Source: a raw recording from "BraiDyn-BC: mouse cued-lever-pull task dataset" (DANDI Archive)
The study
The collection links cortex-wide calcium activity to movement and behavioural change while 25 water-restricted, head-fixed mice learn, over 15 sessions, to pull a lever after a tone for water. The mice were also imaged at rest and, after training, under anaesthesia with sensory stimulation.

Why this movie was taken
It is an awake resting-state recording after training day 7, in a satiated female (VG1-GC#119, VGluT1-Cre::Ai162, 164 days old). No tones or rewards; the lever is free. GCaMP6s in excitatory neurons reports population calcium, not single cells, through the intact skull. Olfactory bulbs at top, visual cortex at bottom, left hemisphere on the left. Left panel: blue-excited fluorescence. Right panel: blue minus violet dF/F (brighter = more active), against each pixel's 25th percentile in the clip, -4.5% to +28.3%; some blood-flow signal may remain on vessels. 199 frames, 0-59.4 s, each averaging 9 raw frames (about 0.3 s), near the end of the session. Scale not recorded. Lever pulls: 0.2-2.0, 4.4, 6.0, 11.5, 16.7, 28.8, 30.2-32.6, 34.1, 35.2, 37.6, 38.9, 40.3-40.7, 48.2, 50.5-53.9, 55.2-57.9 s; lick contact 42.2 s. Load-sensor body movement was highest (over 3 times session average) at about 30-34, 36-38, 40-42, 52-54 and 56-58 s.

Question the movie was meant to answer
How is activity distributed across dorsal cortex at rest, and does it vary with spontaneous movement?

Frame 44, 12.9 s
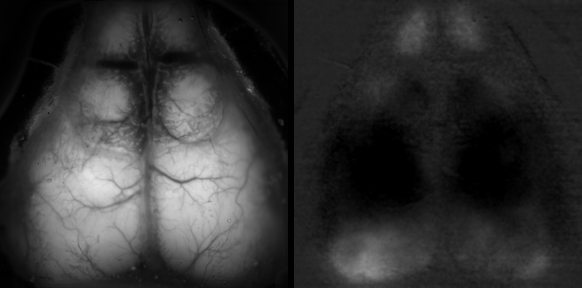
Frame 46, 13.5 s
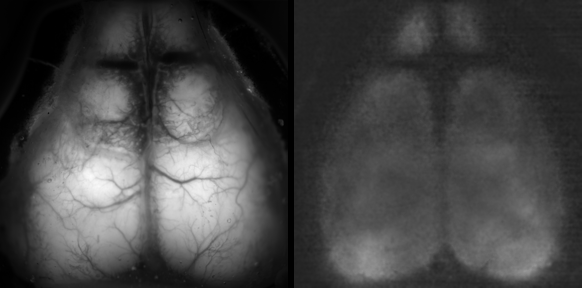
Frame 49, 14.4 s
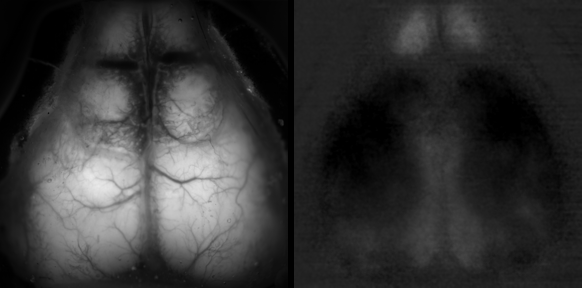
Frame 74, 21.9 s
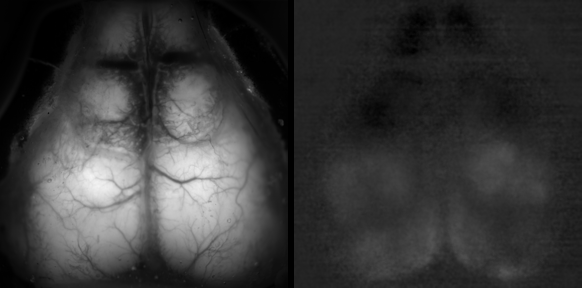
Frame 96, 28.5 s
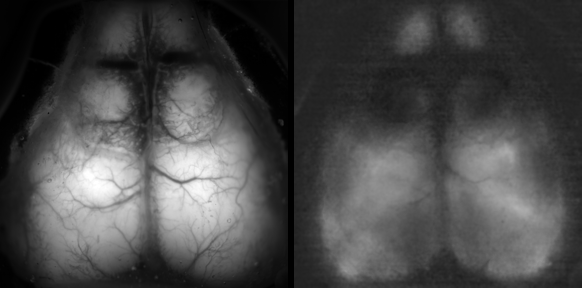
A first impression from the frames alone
Frontal bursts come in doublets about 0.6 s apart, with retrosplenial cortex peaking between them at least once. My notes record frontal peaks at 9.6 and 10.2 s, 15.0 and 15.6 s, and 27.0 and 27.6 s, each pair separated by exactly two averaged frames. At 15.0 s the sheets show symmetric frontal patches with a V-shaped retrosplenial pair. Retrosplenial cortex peaked at 15.3 s, when frontal cortex had dimmed. A 0.6 s alternation sits at the sampling limit of 0.3 s averages, so a faster rhythm could be folded into it. Inference: frontal and retrosplenial cortex may exchange activity in a short oscillation or fast reverberating sequence at rest, rather than firing isolated bursts. Sensor decay makes full-depth alternation at this rate surprising, so subtraction error must be excluded.

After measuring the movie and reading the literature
Frontal double flashes are real, rhythm unsupported
In one minute from a resting mouse the front of the cortex really did flash in pairs 0.6 s apart, but only about as often as irregular flashing would, and retrosplenial cortex peaked between the two flashes in just two of six pairs.

The pairing and the rhythm are separate questions. In this minute from one resting mouse, anterolateral frontal cortex on both sides lit up in short bursts, and the 3 of 3 named pairs are in the pixels. The dips appear in blue fluorescence, are not matched in a violet signal reconstructed from the two panels, are not image motion, and agree across hemispheres with r=0.99. Averaging could not have split one single-peaked burst into two, though it could hide or fold a faster rhythm.

The test that would settle the rhythm, autocorrelation and phase at 30 frames per second with the measured violet channel, could not be run here. What can be counted does not support it. Two frames is the shortest gap at which two peaks can be seen, and 6 of 34 intervals were that short, beside 5, 5, 5 and 4 at the next lengths. A first-order noise model gave 4.3 and spectrum-matched surrogates 4.7 (p=0.27, 0.34). There was no extra power near 1.67 Hz. Against this, six exceeds the usual range of a random-burst simulation (up to 5), and slower bands show uncorrected excess in all three resting mice, so mild clustering is possible.

Retrosplenial cortex peaked between the bursts in 2 of 6 pairs, where about 1.3 are expected. The mean hump was nominally significant (p=0.027), but without the striking frame 52 it vanished (p=0.44). In this mouse retrosplenial signal did rise in the 0.3 s after 14 of 18 isolated bursts (p=0.005), yet after the first burst of a pair it rose in only 2 of 6, and the other two resting mice did not show it (6/18, 6/25). I therefore do not use it to explain the pairs.

Sharp frontal peaks were common in the 3 resting movies (14, 11 and 24) and rare in the 3 task movies (1, 1 and 0). Only one mouse was seen in both conditions, so state and animal are not fully separated. Fast power fell with movement in 2 of 3 resting mice.

What the bursts are is untested. Quiet-wake slow-wave-like activity is an inference; anterior-to-posterior delta waves are known under anaesthesia (PMC5648115). The two other resting mice have a separate group of large brief events, 17 and 7 in a minute, resembling aberrant events in some GCaMP6 lines (PMC5604087). The authors report none in their animals, and 0.3 s averages without LFP cannot decide. In this movie no such group is clear. The doublets are real, but most likely a coincidence of frequent irregular bursts.

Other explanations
1. Short frontal-retrosplenial oscillation or reverberating sequence, about 7%. For: frame 52 map; hump p=0.027. Against: middle-frame maximum in 2 of 6; hump depends on frame 52 (p=0.44 without it); the doublet around frame 44 goes the other way, -2.35; other resting mice have mean humps -1.79 and -1.38 and zero-lag correlations +0.59 and +0.69. Untested above 1.67 Hz.
2. Epileptiform-like events of some GCaMP6 lines (PMC5604087), as the nature of the bursts rather than their timing: about 15% for this mouse, and more open in the other two. For: brief, anterolateral, bilateral, refractory 0.5-1 s, 0.1-0.5 Hz, double-peaked frontal LFP in one mouse. In VG1-GC#125 17 sharp events stand apart (16.4-44.6%, next lower 8.9%; 0.28 per s), in VG1-GC#130 7 (14.4-33.0%, next 5.6%; 0.12 per s); VG1-GC#125 events cover most of cortex. Against: in this movie there is no clear gap and only 3 sharp events reach 10%; the authors report no aberrant short, large events; 0.3 s averages cannot measure true width, and no LFP.
3. Quiet-wake or drowsy slow-wave-like activity: an untested physiological form of the best explanation. For: fast frontal power is lower with movement here (Spearman -0.49, p=0.006) and in VG1-GC#130 (-0.68). Against: no relation in VG1-GC#125 (-0.07, p=0.72); no arousal measure.
4. Subtraction, blood flow, motion or light, about 2%: blue presence, flat reconstructed violet, still image, opposite sign in neighbouring cortex.
5. Noise splitting one long event, about 1%: r=0.99 across hemispheres.
6. Lever responses: 32% of large peaks within 0.6 s of a lever event against 29% by shift; whisking and face untested.

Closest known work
Nearest: PMC5648115 (opened, passages): transcranial GCaMP6, delta-band activity from frontal somatomotor to visuoparietal cortex under ketamine/xylazine, ~1.5 Hz peak absent in wakefulness, lags about 0.08 s. Same: anterior before posterior, similar band. Differs: anaesthetised and rhythmic, shorter lag; here awake by record, no peak at the claimed rate. Left as new: only that close pairs of frontal bursts occur in these resting recordings, with no pairing mechanism shown.
PMC5604087 (opened, passages): aberrant anterolateral bilateral events in GCaMP6 mice. Same: place, symmetry, brevity, similar rate. Differs: mainly Emx1-Cre with Ai93, LFP-confirmed; Ai162 did not appear in the passages searched.
PMC5401891 (opened, passages): voltage-imaged slow-wave motifs from anaesthesia towards waking, one from somatosensory to visual and retrosplenial cortex. Differs: anaesthesia/sedation, voltage; frontal doublets not seen in passages.
PMC12307678 (opened, passages): source data, no such analysis.
PMC11116703 (not opened): retrosplenial contribution during anaesthesia.

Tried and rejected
Interval counts at two prominences with IAAFT and AR(1) surrogates; eight spectral bands in six movies; retrosplenial hump with and without frame 52; posterior hump, p=0.084; middle-frame maxima and isolated-burst steps with shift nulls; lever timing; random-burst simulation. Many tests, uncorrected.
Rejected from my first draft: that a lagged posterior follower explains the doublets (2 of 6 only), that bursts form no separate cluster in any mouse (they do in the two others), and that task movies have no sharp peaks (they have 1, 1 and 0 against 14, 11 and 24 at rest).
Processing: a 0.3 s average cannot split one single-peaked event into two, but it can alias a faster rhythm. The 25th-percentile baseline sets levels, not timing. The excerpt is one minute late in one session.

